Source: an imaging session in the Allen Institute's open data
# Strong gratings quieten most interneurons in upper visual cortex, and slow ones do so more when slanted

One might expect inhibition in the visual cortex to grow with the stimulus. In the top 300 micrometres of this mouse's primary visual cortex, most inhibitory neurons did the opposite. They were busy in front of a blank grey screen or very faint stripes, and high-contrast moving stripes suppressed four of them for every one they excited.

The larger surprise was a preference that most of them shared. Four cells in five were more active when slowly drifting stripes were vertical or horizontal than when they were slanted. The preference ran through every depth, and it held in cells that the stripes excited as well as in cells they suppressed. The suppression also had a short memory for orientation: it weakened when the same orientation came twice in a row.

## The circuit and the experiment

Cortical inhibition comes from several families of interneurons. Parvalbumin (PV) cells inhibit the cell bodies of excitatory neurons, and somatostatin (SST) cells inhibit their dendrites. VIP cells mainly inhibit SST cells and are inhibited by them in return. Two further families, Lamp5 and Sncg, are concentrated near the surface. Because interneurons inhibit one another, a stimulus that recruits one family can shut down another.

Here the calcium indicator jGCaMP8s was targeted to all these families at once, in a five-month-old female mouse. Eight planes, each 400 µm wide and lying 32 to 286 µm deep, were imaged about 11 times a second. They span layer 1 and layer 2/3 and held 523 cell bodies, counting once any cell that appeared twice. Nothing in the recording identifies a cell's family, so every such assignment below is a guess.

The mouse had no task and was free to run, which it did 18% of the time. It saw 1,091 drifting gratings in eight directions, each lasting two seconds and followed by one second of grey. In one kind of block, contrast varied from 5% to 80% at a drift rate of one cycle per second (1 Hz). In the other, drift rate varied from 1 to 15 Hz at 80% contrast. Both blocks ran twice, with six minutes of grey at half time. On 29 scattered blank trials no grating appeared. The record only numbers the gratings, so their contrasts, speeds and directions are inferred from that order. The responses fit the inference, but the labels vertical, horizontal and front-to-back also assume the usual starting direction.

Activity is given as ΔF/F, the percentage by which a cell's fluorescence exceeds its baseline. Differences are in percentage points, with standard errors. Unless stated otherwise, responses are measured against blank trials, allowing for running and for the cell's level just beforehand. Counts of cells use a threshold of p < 0.01.

## Most interneurons are busier on grey than during strong gratings

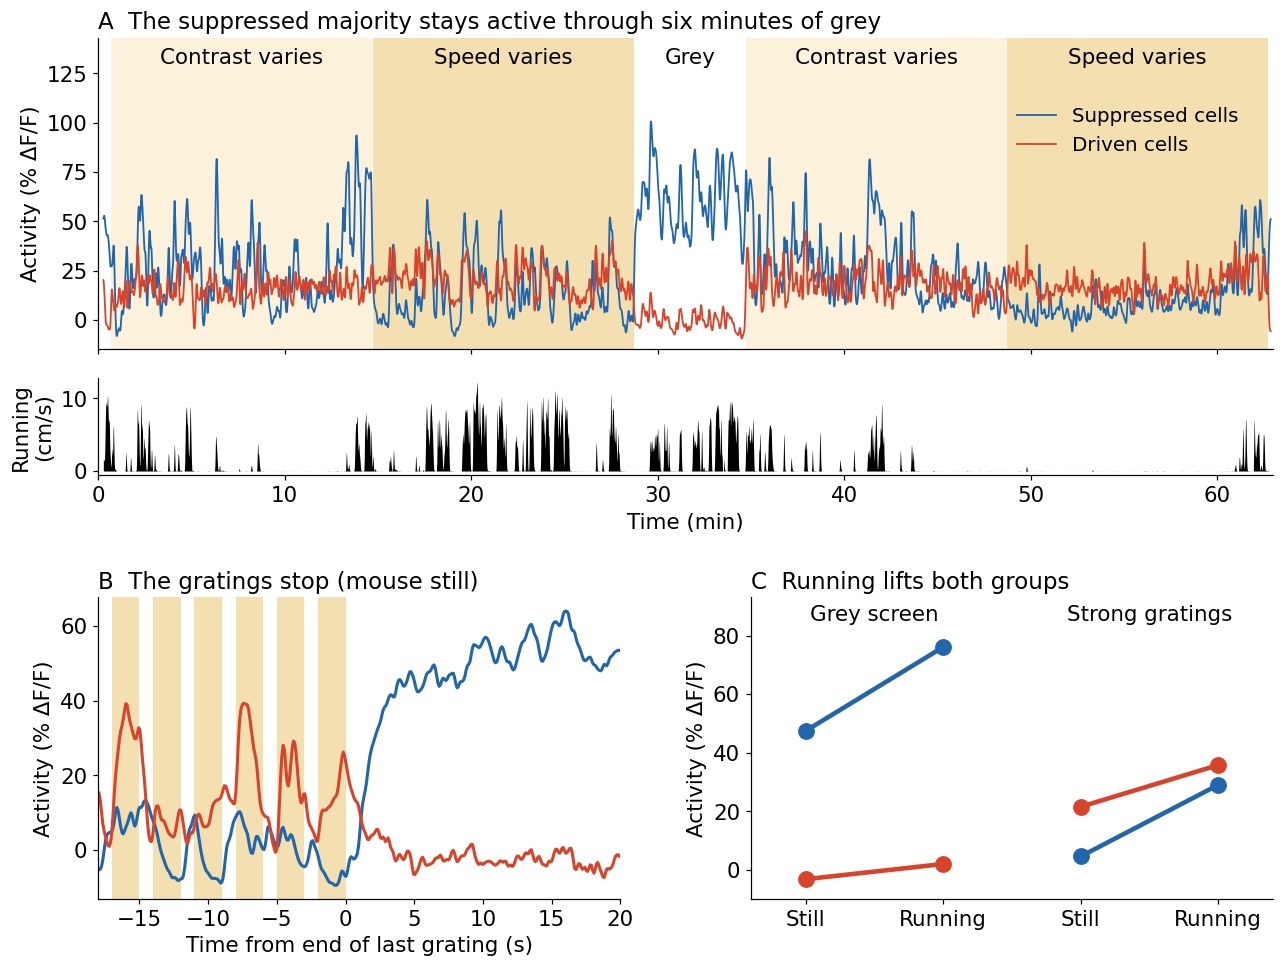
Gratings of 80% contrast, taking all speeds together, suppressed 297 cells (57%), by 26 points on average. They excited 75 cells (14%), also by 26 points. The other 151 lay between. I call these the suppressed, driven and intermediate cells, although they are stretches of a continuum. A cell's place on it was stable: responses in the two halves of the session correlated at 0.93 across cells, and 99% of the cells suppressed in the first half were again below blank in the second.

With the mouse standing still, the suppressed cells sat at 46% ΔF/F on the grey screen and at 4% during strong gratings. The driven cells went the other way, from −3% to 21%. When the gratings stopped at half time, the suppressed cells climbed halfway to their new level in under two seconds, without any movement of the wheel (panel B). They stayed high for the whole six minutes, sagging only from 52% to 39%. Their grey-screen activity is therefore more than a rebound, although the mouse ran for over a third of that period and arousal may have helped sustain it.

The suppressed cells' calcium began to fall about 0.2 s into a strong grating. Their firing, as estimated from that signal, dropped to about a sixth of its blank-trial level. Stray light from the surrounding mesh of fibres, the neuropil, does not explain the result. Subtracting that signal in full still left 265 cells suppressed and 90 driven.

Suppression of this kind is known in particular families. High-contrast gratings suppress VIP cells and excite SST cells (Millman and colleagues, eLife, 2020). Gratings also suppress Sncg cells, increasingly so as they get larger (Bugeon and colleagues, Nature, 2022). That second study, which used brief patches of finer stripes, found the other families predominantly excited. The suppressed majority here may reflect longer, coarser gratings. It may also reflect the method, since calcium imaging favours cells with large calcium signals and probably under-reports fast-spiking PV cells. These counts do not measure the total inhibition that an excitatory neuron receives.

## Four cells in five favour vertical and horizontal

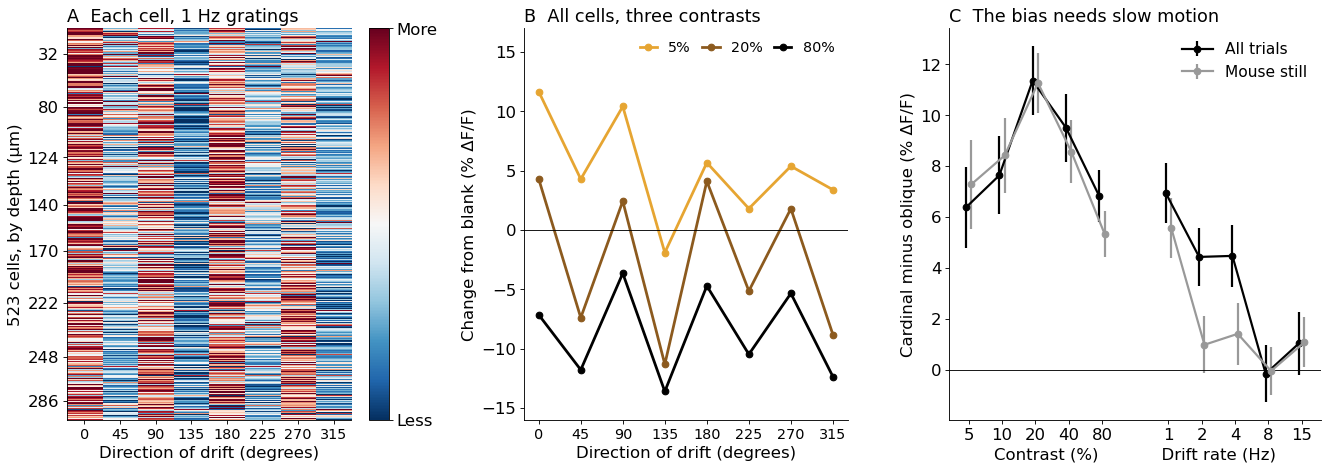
At 1 Hz, 412 of the 523 cells (79%) were more active for vertical and horizontal gratings, the cardinal orientations, than for oblique ones. Only 21 showed the reverse. With the labels shuffled, typically one cell passed as cardinal-preferring, and never more than 66 in a thousand shuffles.

The pattern lies within single cells. In 259 of them, each of the four cardinal directions gave more activity than each of the four obliques. Chance would produce that order in one cell in 70, and only three cells had the opposite order. A typical interneuron here thus has a tuning curve with four lobes, unlike the one or two lobes of a classical orientation-selective neuron.

The effect is large. Across the population, cardinal gratings gave 8.1 ± 0.6 points more activity than oblique ones. Tilting a grating by 45° lowered activity about as much as raising its contrast fivefold. The gap was 6 points at 5% contrast, 11 at 20% and 7 at 80%. At 20% contrast, orientation set the sign of the average response: all four cardinal directions left the population slightly above blank, and all four obliques pushed it below (panel B).

The bias appeared in 82% of suppressed cells and 68% of driven cells, and in 65% to 86% of the cells in each plane. It needed slow motion, however. It was absent at 8 and 15 Hz, and in the still mouse it had nearly gone by 2 Hz (panel C). Part of that loss may be a floor, because fast gratings leave little activity to modulate.

The mouse ran equally during the two kinds of grating, and 378 cells showed the bias on still trials alone. It recurred in both halves of the session. The neuropil carried the same bias, but 355 cells kept it after full subtraction, and it was about as common among the brightest cells as among the dimmest (74% and 80%). Nor did it erase individual tuning. Population patterns from one half of the session identified the direction of strong gratings in the other half on 77% of trials, against 12.5% by chance.

Mouse visual cortex is known to over-represent cardinal orientations (summarised by Wiesbrock and colleagues, Frontiers in Cellular Neuroscience, 2022). The probable mechanism here is pooling. An interneuron that sums many excitatory neighbours averages away their separate preferences and keeps whatever bias they share. That would give four lobes, with the same sign in driven and suppressed cells. Two rivals remain open. Slow cardinal gratings might evoke different eye movements, for which no measurements were available. They also line up with the edges of the screen, so the bias could partly belong to the display.

## Contrast divides the cells, while speed lowers most of them

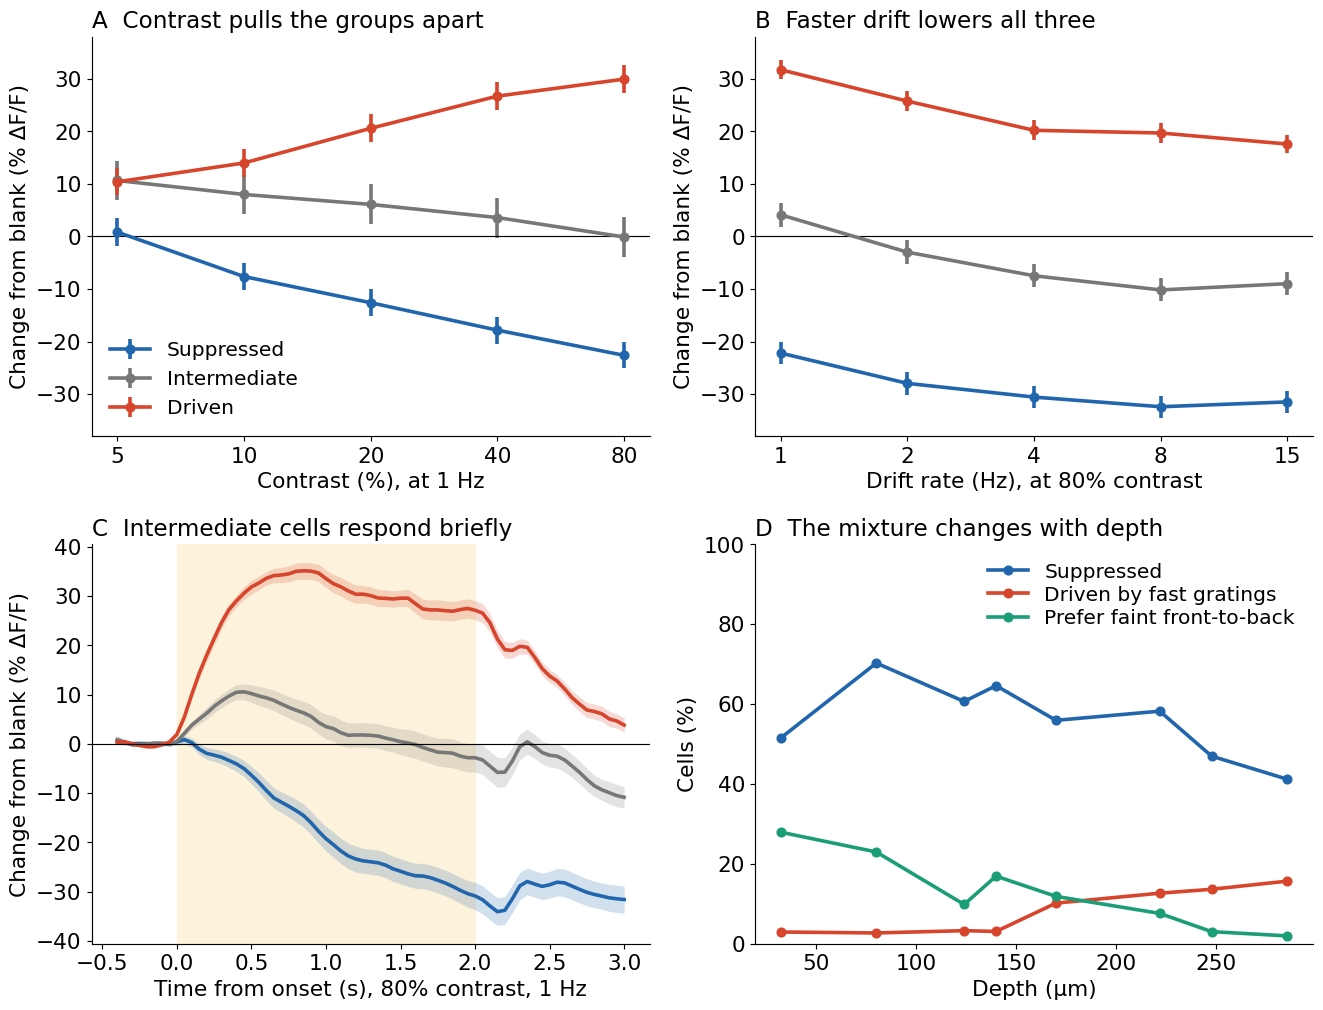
As contrast rose from 5% to 80%, the driven cells climbed from 10 to 30 points above blank. The suppressed cells fell from 1 point above blank to 23 below, by a fairly even step with each doubling. This mirror image fits the mutual inhibition between VIP and SST cells proposed by Millman and colleagues. The faintest gratings were mildly exciting overall, leaving about two-thirds of all cells above blank.

The intermediate cells were far from indifferent. They responded best to the faintest gratings, at 11 points above blank. A strong, slow grating lifted them by a similar amount at 0.45 s, but the response was gone before the grating ended (panel C). They probably receive visual excitation that is then cancelled by a suppression growing with contrast.

Speed broke the mirror. From 1 to 8 Hz the driven cells fell from 32 to 20 points above blank, the intermediate cells from 4 above to 10 below, and the suppressed cells from 22 below to 32 below. In all, 405 cells were more active at 1 Hz than at 8 Hz, and only 29 did the opposite.

The driven average hides a split, however. About half of those cells held near 30 points at every speed, while the rest fell from 26 to 2. Cells sorted this way in one half of the session behaved the same way in the other. The simplest explanation is that slow gratings supply a widely shared excitation that fast gratings lack, while the suppressing influence works at all speeds.

## The mixture changes with depth

Two minorities had opposite depth profiles (panel D above). Forty-one of the driven cells were excited even by fast gratings, at 4 Hz and above. They made up 3% of cells in the upper four planes and 13% in the lower four, reaching 16% in the deepest. Their position and their response to large, strong stimuli would suit SST cells or some PV cells.

Near the surface lay cells with a taste for faint motion in one direction. At 5% and 10% contrast, 69 cells preferred front-to-back over back-to-front motion, and just one preferred the reverse. They made up 25% of cells in the top two planes and 3% in the bottom two. The preference came largely from 16 trials on which the mouse moved. In the top two planes it was 12 ± 3 points on those trials and 3 ± 2 in the still mouse, where the depth difference was no longer reliable. At higher contrasts the balance reversed, with 10 cells preferring front-to-back and 58 back-to-front.

A preference for faint front-to-back motion, strengthened by running, is the signature that Millman and colleagues found in VIP cells of layer 2/3. Here it was commonest at 32 µm, nominally layer 1, where VIP cells are a minority. Other superficial families may share the input that produces it.

Suppressed cells were plentiful everywhere, from 70% of cells at 80 µm to 41% at 286 µm, without a reliable trend across planes. They are probably too numerous and widespread to be one family.

## Suppression weakens when an orientation repeats

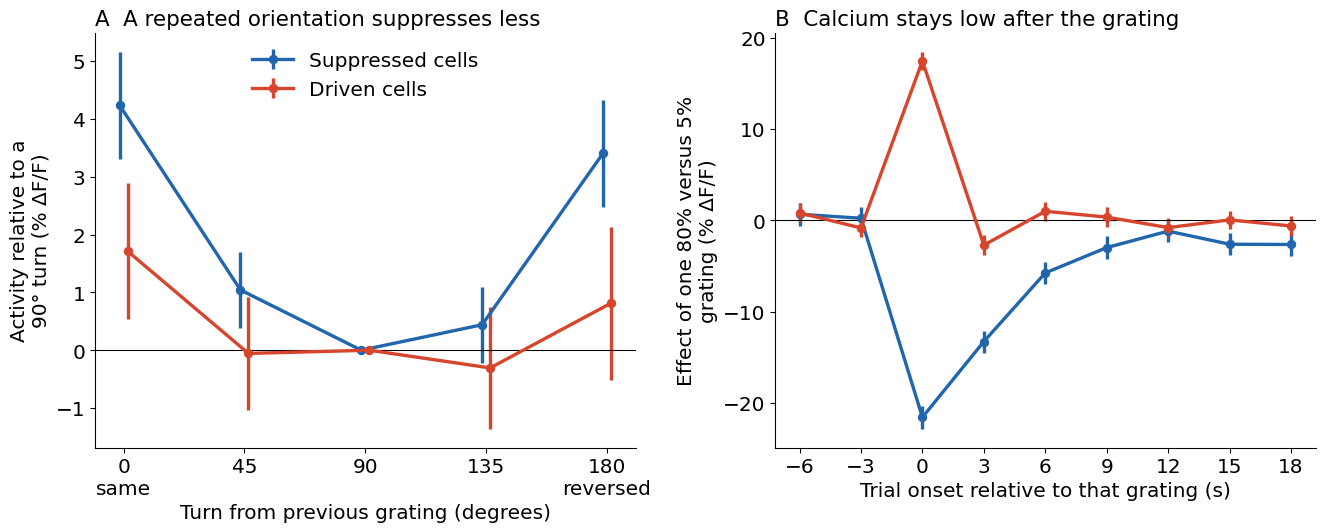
When a strong grating followed another of the same orientation, the suppressed cells were 3.9 ± 0.7 points more active than after a perpendicular one. That removes roughly a seventh of their suppression. Of the 297 cells, 148 showed the effect individually and none showed its opposite.

The memory was for the tilt of the stripes and hardly at all for their direction. The same direction gave 4.2 points of relief, the same stripes moving backwards gave 3.4, and a 45° turn gave about 1 (panel A). The relief appeared in both halves of the session, in estimated firing, and more weakly (2.6 points) in the still mouse.

Adaptation usually makes a neuron respond less to a repeat. These cells became more active, which suggests that what adapts is the pathway holding them down. That pathway would have to be tuned for orientation and remain weakened across a one-second gap, which points to cortical neurons or their synapses. The driven cells as a group showed no matching loss of response (a change of +1.3 ± 1.0 points).

A second, larger after-effect need not be a memory in the circuit. An 80% grating, compared with a 5% one, lowered the suppressed cells' calcium by 22 points during its own trial, by 13 on the next and by 6 on the one after (panel B). The driven cells carried over little. The tail vanished from the estimated firing, so slow calcium kinetics could explain it, although that estimate would also absorb a real, slow recovery of firing.

## Running lifts both groups, by different rules

Activity rose with running in 396 cells (76%) and fell in only 17. The suppressed cells gained 31 points on the grey screen and 25 during strong gratings, amounts that were not reliably different (first figure, panel C). Running thus added a roughly fixed amount and left the visual suppression intact. These cells were less active in a mouse running before strong gratings (29% ΔF/F) than in a mouse standing before grey (46%).

The driven cells gained only 6 points on grey but 15 during gratings. The 95% interval for that difference was 4 to 12 points. For them, running worked more like an amplifier of visual input.

This resembles a known division. Most VIP and PV cells respond to running even in darkness, whereas SST cells largely need visual stimulation to do so (Pakan and colleagues, eLife, 2016). Plausibly the suppressed cells receive an arousal signal directly, perhaps through acetylcholine, while the driven cells inherit theirs from visually active excitatory neighbours. Without pupil measurements, running and arousal cannot be separated here.

## Little fades over the hour, and almost no cell is indifferent

The driven cells adapted within a slow, strong grating, though not a fast one. Their calcium sagged by about a quarter from its peak, and their firing probably fell further. Yet they recovered between trials. In the still mouse, their rise at the onset of that slow grating was 23, 20, 21 and 20 points in the four successive blocks. The suppressed cells were equally steady, separating 5% from 80% contrast by about 22 points in the first contrast block and 21 in the second. Overall activity in the still mouse did drift, from 2% to 8% ΔF/F between the two speed blocks, but adaptation did not build up.

There was essentially no unresponsive class. All 523 cells distinguished among the stimuli better than chance, and 511 still did after full neuropil subtraction. Cells that never became bright enough to be detected are missing from this count. Even so, a survey that counted only average excitation by strong gratings would have called 86% of these interneurons unresponsive.

## What probably holds the majority down

The obvious reading is that the driven minority inhibits the suppressed majority. Their opposite contrast curves support it, as does published work on SST and VIP cells. The best candidates are the driven cells that keep responding to fast gratings, since those gratings suppress the majority most. But the groups also seem to share input. Oblique orientation and standing still each lowered both together, and across repeats of the same stimulus in the still mouse they rose and fell together (correlation 0.49). That does not exclude inhibition between them, which shared arousal or stray light could mask. After full neuropil subtraction the correlation was 0.3, and only 0.1 for the cells driven by fast gratings.

My best guess is that two influences combine. One is a shared excitation, strongest for slow, cardinal gratings and raised by running. The other is a suppression that grows with contrast, works at all speeds and adapts to orientation. It could come from that subset of the driven cells or from interneurons below the imaged planes. It could also be a withdrawal of excitation, since in models of surround suppression a large stimulus lowers excitation and inhibition together (Obeid and Miller, eNeuro, 2025). One session in one mouse, with no excitatory cells in view, cannot choose among these. It does show that in this patch of cortex a grey screen is a highly active condition for most interneurons, and that much of their visual signal consists of how far a pattern turns that activity down.

